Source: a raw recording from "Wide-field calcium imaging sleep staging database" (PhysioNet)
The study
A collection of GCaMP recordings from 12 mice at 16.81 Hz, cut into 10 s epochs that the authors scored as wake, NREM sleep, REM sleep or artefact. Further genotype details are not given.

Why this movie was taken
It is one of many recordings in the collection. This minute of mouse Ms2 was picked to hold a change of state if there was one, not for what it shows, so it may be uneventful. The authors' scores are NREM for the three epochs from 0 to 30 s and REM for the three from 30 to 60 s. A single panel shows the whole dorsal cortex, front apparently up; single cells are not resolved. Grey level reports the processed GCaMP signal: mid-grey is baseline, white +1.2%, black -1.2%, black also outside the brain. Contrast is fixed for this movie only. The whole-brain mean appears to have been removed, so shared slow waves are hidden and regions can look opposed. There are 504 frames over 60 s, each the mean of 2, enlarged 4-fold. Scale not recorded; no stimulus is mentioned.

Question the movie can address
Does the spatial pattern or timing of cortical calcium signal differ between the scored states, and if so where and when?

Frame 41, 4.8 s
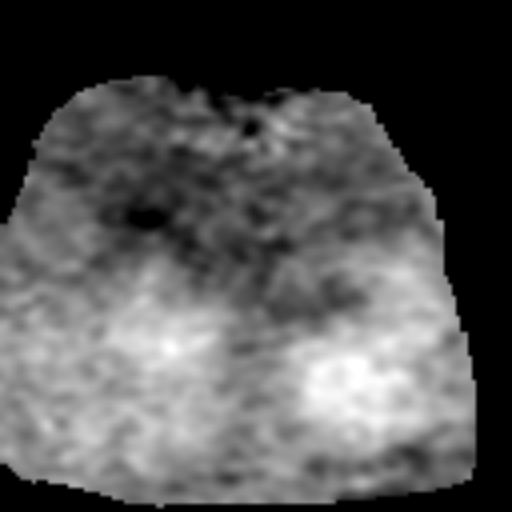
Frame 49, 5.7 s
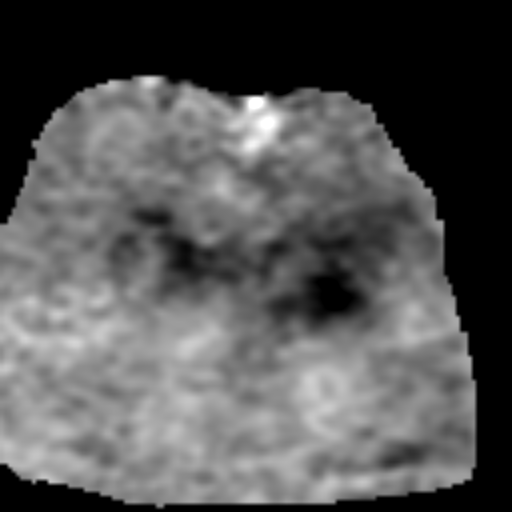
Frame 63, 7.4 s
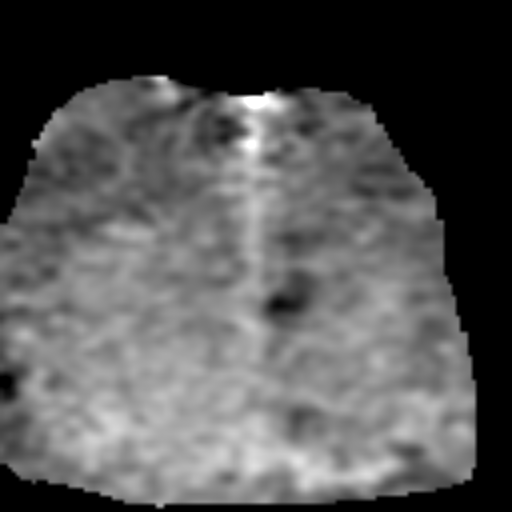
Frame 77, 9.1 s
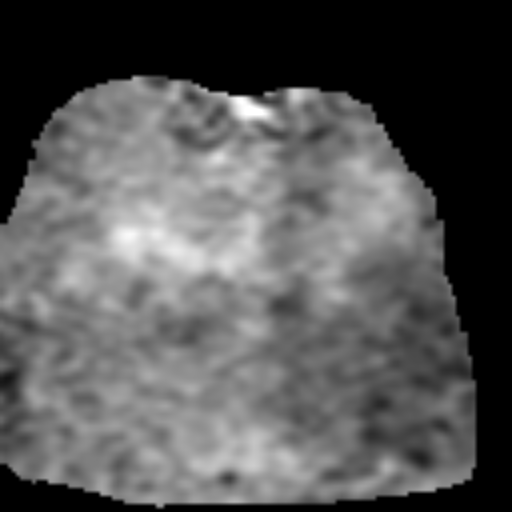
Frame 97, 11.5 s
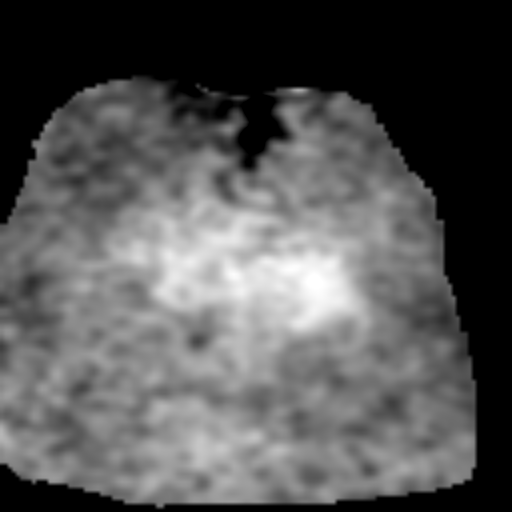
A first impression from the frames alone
The same cortical focus gives both the strongest NREM up state and the deepest lows of both sleep states. Seen: the brightest focus at 3.3, 11.5, 11.9, 17.1 and 23.9 s and the darkest centre at 5.7, 26.5, 47.8, 54.6, 56.5 and 58.1 s overlap at about the same place, while neighbouring cortex moves less. The notes describe these events one by one and do not link them. Known: calcium amplitude varies with expression and with local recurrence. Inference: this could be a high-gain node whose neurons swing furthest either way, so the REM low may be withdrawal of activity from the most engaged NREM circuit rather than suppression of motor cortex in general. The one-sided strength also fits brighter expression or clearer skull there.

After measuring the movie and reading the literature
One lively cortical spot swings both ways
A fixed spot in the right sensorimotor cortex of one sleeping mouse fluctuates more than its surroundings and so holds a few of the brightest and darkest moments, which follows from its large fluctuations and does not show that REM sleep switches off the circuit most used in NREM sleep.

The tests this claim most needs (unregressed mean, baseline fluorescence, haemoglobin, limb mapping) cannot be run from these files. Those that can be run support a fixed variable spot but not the REM idea.

The spot is real. In the right hemisphere, about 16 pixels from the midline (limb or trunk cortex is inference), one site has the largest variance in NREM and REM, in six of six epochs. The two brightest NREM events and the deepest NREM low lie there. But of eleven listed moments it holds the strongest excursion in six, ties in one and fails in four. Counted over all one-second windows it is the extreme in only 4 of 30 NREM highs, 1 of 30 NREM lows and 3 of 30 REM lows; REM lows are mostly left-sided, 21 of 30. So the claim narrows to a few of the largest NREM excursions and some REM lows.

Finding highs and lows together is mostly what large variance gives. Surrogates with the same covariance reproduce the high/low map correlation, and scaling by SD abolishes it. Against this reading, the overlap of the most extreme NREM pixels exceeds all 25 surrogates and the NREM low survives scaling, so something beyond simple variance may be present in this half-minute. It is not reproduced in the other five movies. Elsewhere in the same mouse a left spot is the variable site that is high and low, so neither the spot nor its side is privileged.

Processing could have contributed. Mean removal makes a large-amplitude site positive or negative against the rest; the display clips the deepest and brightest values; pairs of frames are averaged, which can alias heartbeat; and the minute was chosen for a state change.

The site recurs within two pixels in two of three other Ms2 recordings, weakly in the third, and not at the same unregistered pixel in two other mice. It also shows the largest 3.3 Hz rhythm in fc3 and fc7, probably breathing or aliased heartbeat. That hints at a local scale factor, but site-by-site ratios agree only in part, so expression, optics, vessels and local circuitry remain untested alternatives.

REM withdrawal from the most engaged NREM site is not supported. The drop tracks NREM variance in this movie (0.54) but is largest on the left, and the relation is zero or negative in three of three other NREM-to-REM movies; one of them, Ms8, does relate the drop to NREM highs (0.66). Somatomotor quiet with posterior activation in REM is already published (PMC9653484). What remains is one variable site in one mouse.

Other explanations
1. Real local circuit with strong recurrence or drive (limb/trunk cortex), in all states: about 18%. For: compact, fixed, coherent with left somatomotor spots, extra NREM overlap (0 of 25 surrogates reach it). Against: also largest for the 3.3 Hz line, though breathing-linked neural activity could do that. Cannot be separated from optical scale without baseline fluorescence.

2. Residual blood volume, pulsation or motion at a vessel or window defect: about 10%. For: 3.3 Hz is in the breathing range or aliased heartbeat (movie Nyquist 4.2 Hz); PMC5648115 ascribes a residual ~4 Hz peak to aliasing or physiology. Against: slow excursions follow somatomotor partners.

3. REM withdraws activity from the most engaged NREM site (the reader's idea): about 2%. For: REM drop against NREM SD r=0.54 in fc3; spot at the 96th percentile of drop. Against: drop against NREM highs 0.40; largest drop is the left spot (61,33; 0.71%); r(drop, NREM SD) 0.00, -0.34, -0.22 in the other 3 of 3 NREM-to-REM movies. r(drop, NREM high) is 0.12, 0.37, 0.66 there, so Ms8 favours a weaker form.

4. Noise alone: rejected, position repeats in 6 of 6 epochs.

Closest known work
Nearest: PMC9653484 (opened, passages), cortex-wide calcium imaging of mouse sleep. Same: somatosensory cortex more active in NREM, motor cortex suppressed and retrosplenial/visual cortex raised in REM; a somatosensory component (PC2) higher in NREM; REM-like states within NREM. Differs: regional averages and mostly bilateral components; no single-spot comparison of highs and lows in the passages read. What is left as new: only that one site in one mouse has unusually large variance.

PMC5648115 (opened, passages): related GCaMP system, 16.8 Hz, ~78 um pixels, global signal regressed, anterior-posterior anticorrelation under anaesthesia, residual ~4 Hz peak ascribed to aliasing or physiology. Differs: anaesthesia and wake, no NREM/REM.

PMC12119086 (search result only, checks, not opened): haemodynamic contamination of widefield imaging is well recognised.

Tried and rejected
- High-frequency amplitude as a measure of camera noise and so brightness: rejected, because above 2.5 Hz the spot is coherent with left spots (r 0.85-0.92 in fc3) and has a 3.3 Hz line.
- High and low maps as one mirrored axis: far from the spot r is only -0.42 (NREM low) and -0.56 (REM low); REM low resembles NREM low (0.82) but is broader.
- Surrogates in all six movies: the main movie's NREM is the only state block in which overlap beats every surrogate; in most others highs and lows separate more than surrogates. A check returned no output and was rerun smaller as a check.
- Other mice at the same pixel: weak, no landmarks for registration.
- Could not be run: analysis without mean removal, division by baseline fluorescence, haemoglobin correction, atlas or limb-stimulation mapping. These are the tests the claim needs.

